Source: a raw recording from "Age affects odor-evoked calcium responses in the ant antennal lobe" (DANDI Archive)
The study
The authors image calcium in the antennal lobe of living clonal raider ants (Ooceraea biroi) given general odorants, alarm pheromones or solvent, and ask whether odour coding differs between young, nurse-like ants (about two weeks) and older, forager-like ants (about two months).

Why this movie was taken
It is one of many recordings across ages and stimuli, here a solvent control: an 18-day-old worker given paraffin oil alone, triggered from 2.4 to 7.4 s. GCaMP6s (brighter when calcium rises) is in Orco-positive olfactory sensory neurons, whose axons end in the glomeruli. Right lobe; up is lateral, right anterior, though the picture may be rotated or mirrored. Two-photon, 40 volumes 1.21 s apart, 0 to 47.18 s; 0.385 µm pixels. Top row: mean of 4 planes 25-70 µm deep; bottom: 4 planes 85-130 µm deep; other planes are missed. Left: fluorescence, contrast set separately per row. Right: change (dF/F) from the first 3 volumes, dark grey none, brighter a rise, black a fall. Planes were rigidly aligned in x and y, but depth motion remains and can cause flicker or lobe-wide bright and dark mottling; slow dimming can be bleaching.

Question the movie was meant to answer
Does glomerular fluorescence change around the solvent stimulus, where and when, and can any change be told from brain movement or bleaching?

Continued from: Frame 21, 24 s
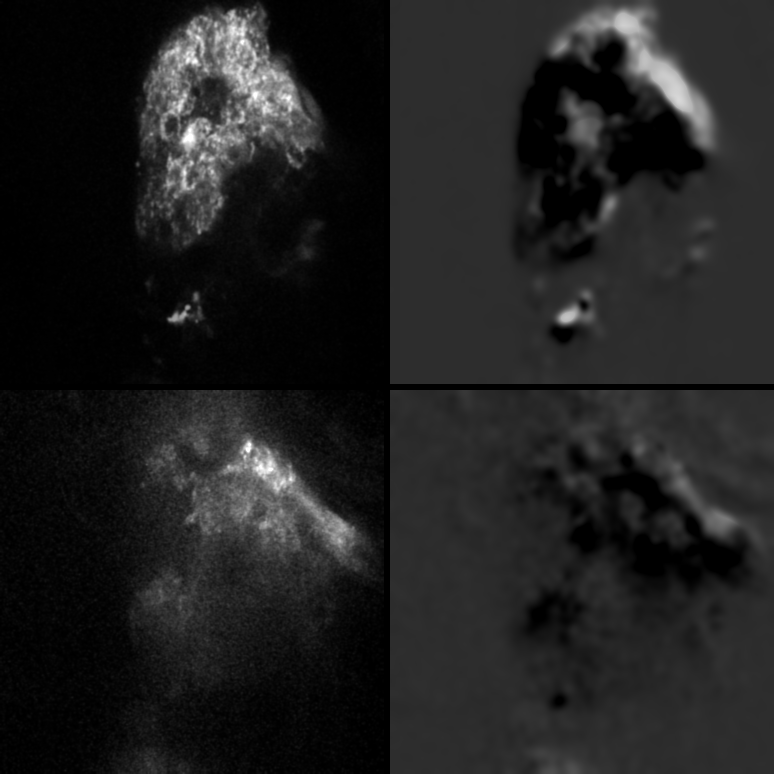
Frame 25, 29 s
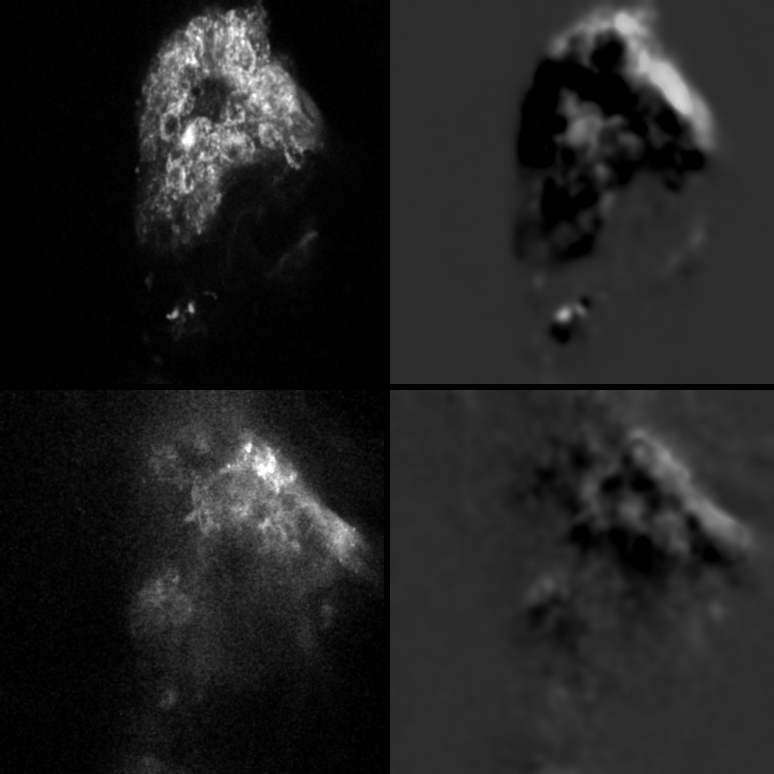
The deep antennal lobe holds its displaced position until about 28 s, then snaps back within one volume, roughly 21.6 s after the trigger ends. The deep margin regains a continuous rise, the glomeruli behind it and the posterior cluster lose much of their fall, and the small labelled spot medial to that cluster reappears as the diffuse medial signal fades. Release of sensory terminals from inhibition could brighten the margin and glomeruli, but this reciprocal exchange of structures fits tissue tilting back in depth better. The recovery also rules out bleaching as the main cause of the 24 s falls.

The superficial lobe follows a different course. The anteromedial process narrows to a thin line at 25 s, curves again at 27 s and is thin again by 29 s, while the puncta rearrange and ring-like rises return among the anteromedial glomeruli. Depths imaged at different moments within a volume could catch different phases of movement, though uneven deformation is also possible. The compact patch stays bright, with no solvent-linked response evident.

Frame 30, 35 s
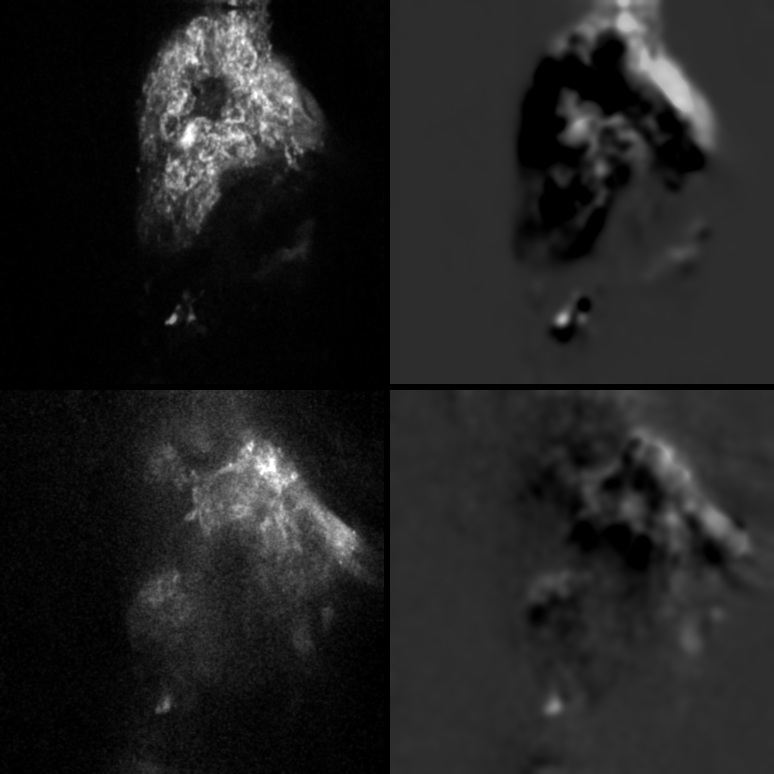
The antennal lobe stays near one position for about 5 s, then shifts again between 34 and 35 s, nearly 28 s after the trigger ends. Superficially, the medial arm's anterior edge pulls back and leaves a new strip of fall, while the faint anteromedial process broadens and the glomeruli medial to the gap show crisper rings. Ring-like rises there could mean sensory terminals firing spontaneously, but the coincident change in the lobe's outline favours a new slice through the tissue. The rise at the extreme lateral edge is unreliable because alignment has smeared the image border there.

In the deep planes, the small spot medial to the posterior cluster almost disappears at 30 s, returns at 31 s and is sharpest at 35 s, when a second elongated structure also stands out anteromedially. Their emergence, with the deep margin nearly fixed, fits a slight depth shift, though local calcium rises remain possible. The compact patch stays bright, arguing against substantial bleaching.

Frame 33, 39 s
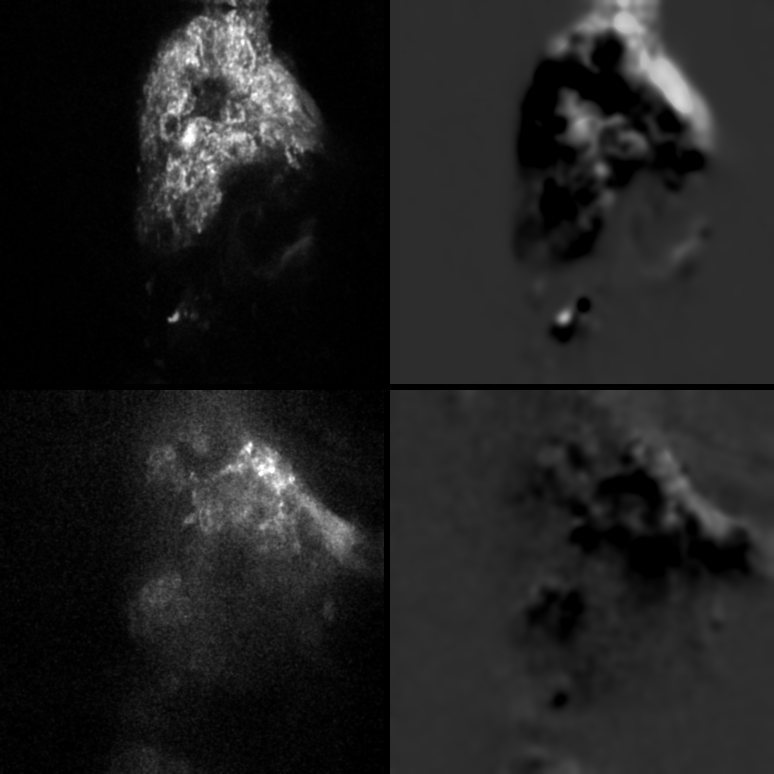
The deep antennal lobe slides back toward its 24 s arrangement about 31 s after the trigger ends, this time over three volumes rather than in one jump. The small labelled spot medial to the posterior cluster fades stepwise, ending as a fall. The elongated anteromedial structure fades with it, while the diffuse signal at the medial end of the field strengthens. Falls spread through the posterior cluster and inside the deep margin, whose anterior rise peaks at 36 s and then weakens.

A gradual loss could suggest bleaching or falling terminal calcium, but the reciprocal medial gain favours slow tilt or drift in depth. It also supports reading the 35 s structures as brought in by movement rather than activated.

Superficially, the puncta nearly vanish at 36 s and partly return, and one anteromedial glomerulus shows a clearer ring-like rise. Spontaneous sensory firing there remains possible, but nearby outlines change too. The compact patch stays bright.

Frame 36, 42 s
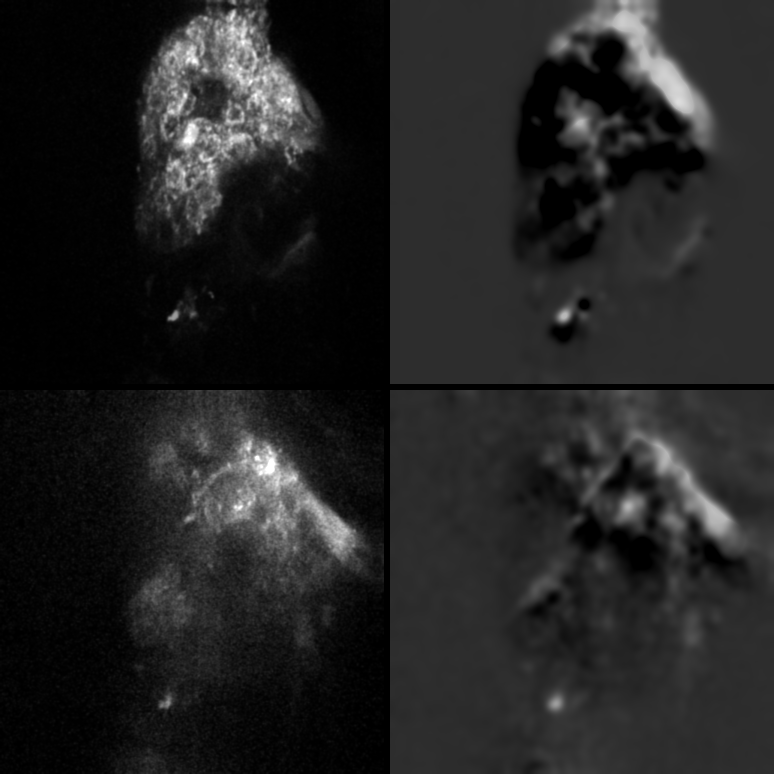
The deep antennal lobe wavers before snapping back: it partly recovers at 40 s, leans further than before at 41 s, when the falls are greatest, then returns within one volume at 42 s, about 35 s after the trigger ends. The small spot medial to the posterior cluster follows the same course, faint at 40 s, gone at 41 s and brighter than its earlier levels at 42 s, when the elongated anteromedial structure also reappears. The deep margin regains a strong, continuous rise, the posterior cluster loses most of its fall, and the diffuse medial signal weakens, repeating the reciprocal exchange seen at 28-29 s. Swings this fast in both directions suggest contractions or slips of the tissue rather than slow drift alone, though their source is not visible.

One glomerular region behind the margin also gains a bright focus. Spontaneous firing of its sensory neurons could do this, but its arrival with the other structures favours a new depth.

Superficially, the puncta multiply at 40-41 s and thin again by 42 s, while the anteromedial process fades and returns. The lobe's outline and compact patch barely change, and the deep recovery again argues against bleaching or a late solvent response.

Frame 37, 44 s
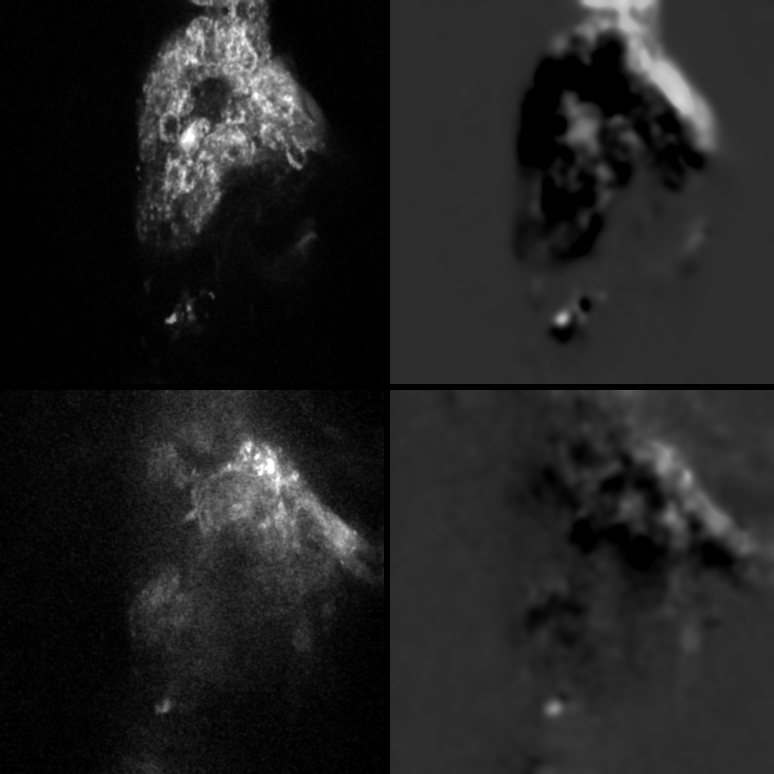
The deep antennal lobe partly backs out of its 42 s position, about 36 s after the trigger ends, so the snap back was not a stable return. The deep margin's rise weakens and becomes patchier. The thin bright edges flanking the glomeruli behind it and the posterior cluster vanish, and the cluster itself slips back into a modest fall. The small spot medial to the cluster persists but shifts slightly medially, so this is not the full 24 s or 39 s arrangement.

The bright focus behind the margin also fades within this one volume. A brief sensory burst could do that, but its loss together with the edge lines favours movement, as I suggested at 42 s.

Superficially, glomerular shells look crisper, a ring-like outline emerges at the medial arm's anterior edge, and the anteromedial process shrinks, probably reflecting a slightly different depth. The compact patch remains bright, and no solvent-linked response appears.

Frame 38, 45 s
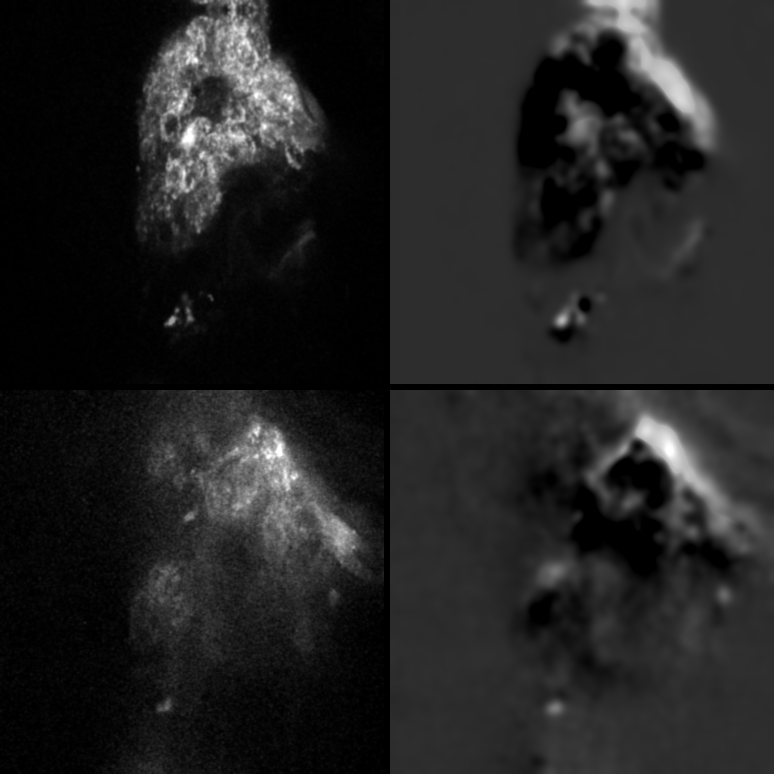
Part of the deep antennal lobe jumps laterally and slightly anteriorly in one volume, about 37 s after the trigger ends, a sideways slip rather than the depth changes of its last excursions. The lateral apex of the deep margin and glomerular tissue just behind it are carried about 7 µm together, creating a strong rise along the new edge and a broad fall where they had been. Anteromedially, a small structure is carried the same way and now stands out as a compact spot, while the elongated structure beside it weakens. Sensory firing could brighten the margin, but would not carry these structures outward together.

The anterior end of the margin, the most posterior glomeruli and the small spot medial to the posterior cluster stay almost still. The cluster itself mostly holds its place too, although a rise at its lateral end with a fall behind hints that some of its depth has shifted. So either one imaged depth slipped while the others stayed, or the tissue stretched; it did not slide as a whole.

Superficially, the lobe's outline and compact patch hold, while the anteromedial process lengthens and the puncta spread. This mismatch fits a movement caught at only some depths within the volume, and gives no evidence of a late solvent response.

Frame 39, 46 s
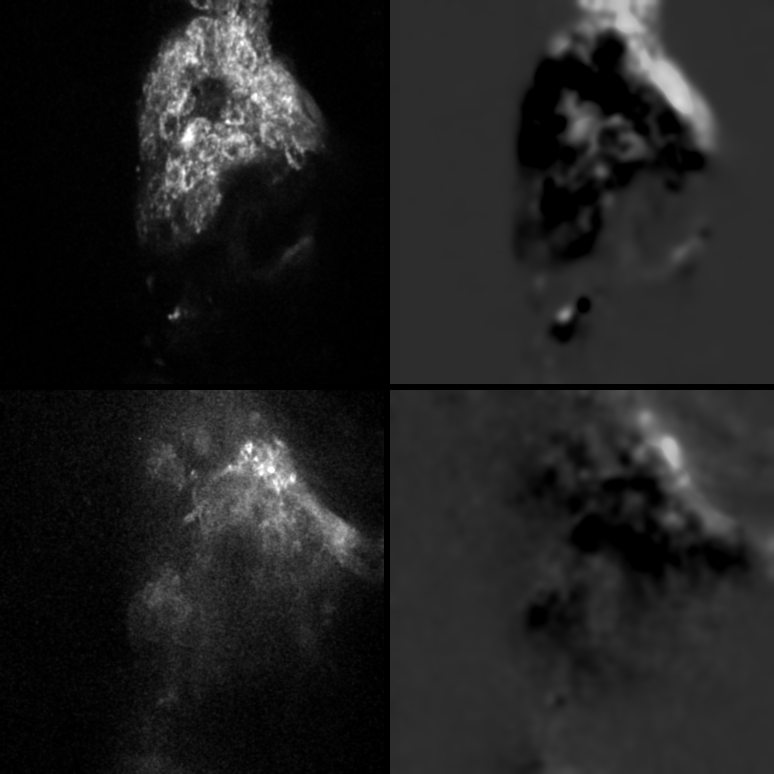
The deep antennal lobe reverses most of its lateral excursion within one volume, nearly 39 s after the trigger ends, but lands in a different slice. The deep margin's apex drops back medially, so the broad rise along its outer edge shrinks to a small focus and a weaker strip. The fall in the glomeruli just behind the apex breaks up, although a band of fall persists further medially. The posterior cluster loses its lateral rise, while the small spot medial to it and the compact anteromedial spot nearly vanish. Their loss suggests a depth change as well as the sideways return.

Several bright foci now stand out at the apex. Sensory axons or terminals firing there could brighten this way, but bundles cut at a new depth are likelier.

Superficially, glomerular shells sharpen and one ring-like rise strengthens between the gap and the anteromedial edge, as it has during earlier shifts; the puncta thin out too. Local spontaneous firing remains possible, but the compact patch stays bright and no solvent-linked response emerges.

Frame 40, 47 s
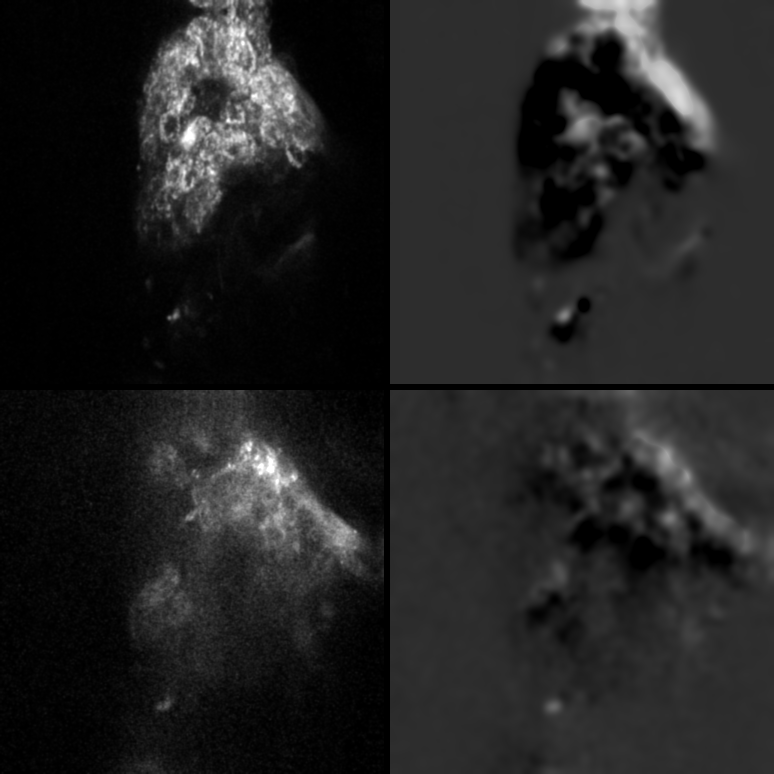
The deep antennal lobe moves back toward its 42-44 s arrangement in the last volume, almost 40 s after the trigger ends, so the brain never settles. The small spot medial to the posterior cluster reappears as a distinct rise, and a faint anteromedial spot returns with it. The strong focus at the deep margin's apex spreads into a patchy strip, while the band of fall behind it breaks into separate pieces. Sensory firing could brighten single spots, but structures returning together with a weakened apex focus favour a new depth.

Superficially, the outline holds, the anteromedial process thins, and the rise at the compact patch strengthens slightly, within the range of motion-related flicker.

Across the recording, no glomerulus shows a convincing rise locked to the solvent. Movement explains most changes, and their reversals, with fluorescence still bright, argue against bleaching as the main cause. The moving baseline could still hide weak or local responses, so this trial cannot show that the sensory neurons were silent.

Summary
Orco-positive olfactory sensory neurons carry odour signals from the antenna to glomeruli in the antennal lobe. Spikes admit calcium into their terminals, and GCaMP6s brightens. Here the terminals outline superficial glomeruli as rings around an unlabelled central gap, and deeper signal follows one margin, perhaps incoming axons.

Brain movement dominated the recording. Between 0 and 11 s tissue jumped back and forth by about 7-9 µm along nearly one direction, often at only some of the imaged depths. Most of the superficial lobe moved outward by 1 s, back medially at 4-5 s and outward again by 7 s, with depths out of register at 6 s; some depths slipped back at 8-10 s and returned by 11 s. After that the superficial glomeruli stayed within about 0.4 µm, and smaller changes in the slice continued. The deep planes were displaced as a block at 1 s. They dimmed most at 24-28 s and 37-41 s, with a partial recovery at 40 s, as other structures appeared or vanished; both final recoveries took one volume. Their lateral apex slipped sideways by about 7 µm at 45 s. Glomeruli stayed bright, and no rise convincingly followed the solvent.

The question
Partly. Fluorescence changes at fixed locations throughout, but I see no convincing glomerular response to solvent. At 0 s the map is already mottled before the trigger. At 6 s, within the stimulus, the broad anterolateral rise comes from tissue at some depths stepping outward, and similar rises remain at 23, 39 and 47 s, long after the trigger. The best test is 5 s against 0 s, when the superficial lobe lay in nearly the same place: no superficial region was more than about 2% brighter. In this ant's ethanol recording, superficial regions rose by up to about 20% at the same moment, and deep glomeruli by far more. Deep local changes during the solvent were no larger than later flicker. The lack of response is not trivial, since clean air alone can drive glomeruli in honey bees (PMC8691435). Abrupt, reversible falls argue against bleaching as the main cause; the compact patch dims by about a tenth, mostly early, so mild bleaching is possible. Because the baseline itself moved, some depths were missed and only one superficial volume could be matched well within the stimulus, weak, local or inhibitory responses cannot be excluded.

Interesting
1. The tissue revisits similar positions, and the deep planes twice recover abruptly (about 28-29 and 41-42 s). Muscle, gut or haemolymph pumping could pull on it; imperfect alignment of single planes could add to the early jumps. I am confident that these are changes of position or slice, but not of their source. Filming the body or recording muscle activity during imaging, with finer depth sampling, would test this.

2. One superficial glomerular region between the gap and the anteromedial edge repeatedly shows ring-like rises (17, 21-22, 30, 35, 39 and 45-47 s). Its sensory neurons might fire spontaneously, with calcium concentrated in the shell. Confidence is low, because nearby outlines often change too and the region as a whole mostly climbs from a fall back to about its baseline. A calcium-insensitive reference marker, tracking in three dimensions and silencing of antennal input would separate activity from motion.

3. The compact patch beside the gap stays bright and looks filled, unlike its ring-shaped neighbours. It could be a densely innervated glomerulus, an axon bundle, or a glomerular shell cut tangentially. I am fairly sure it persists, but unsure what it is. High-resolution stacks with synaptic staining and tracing of single axons would identify it.

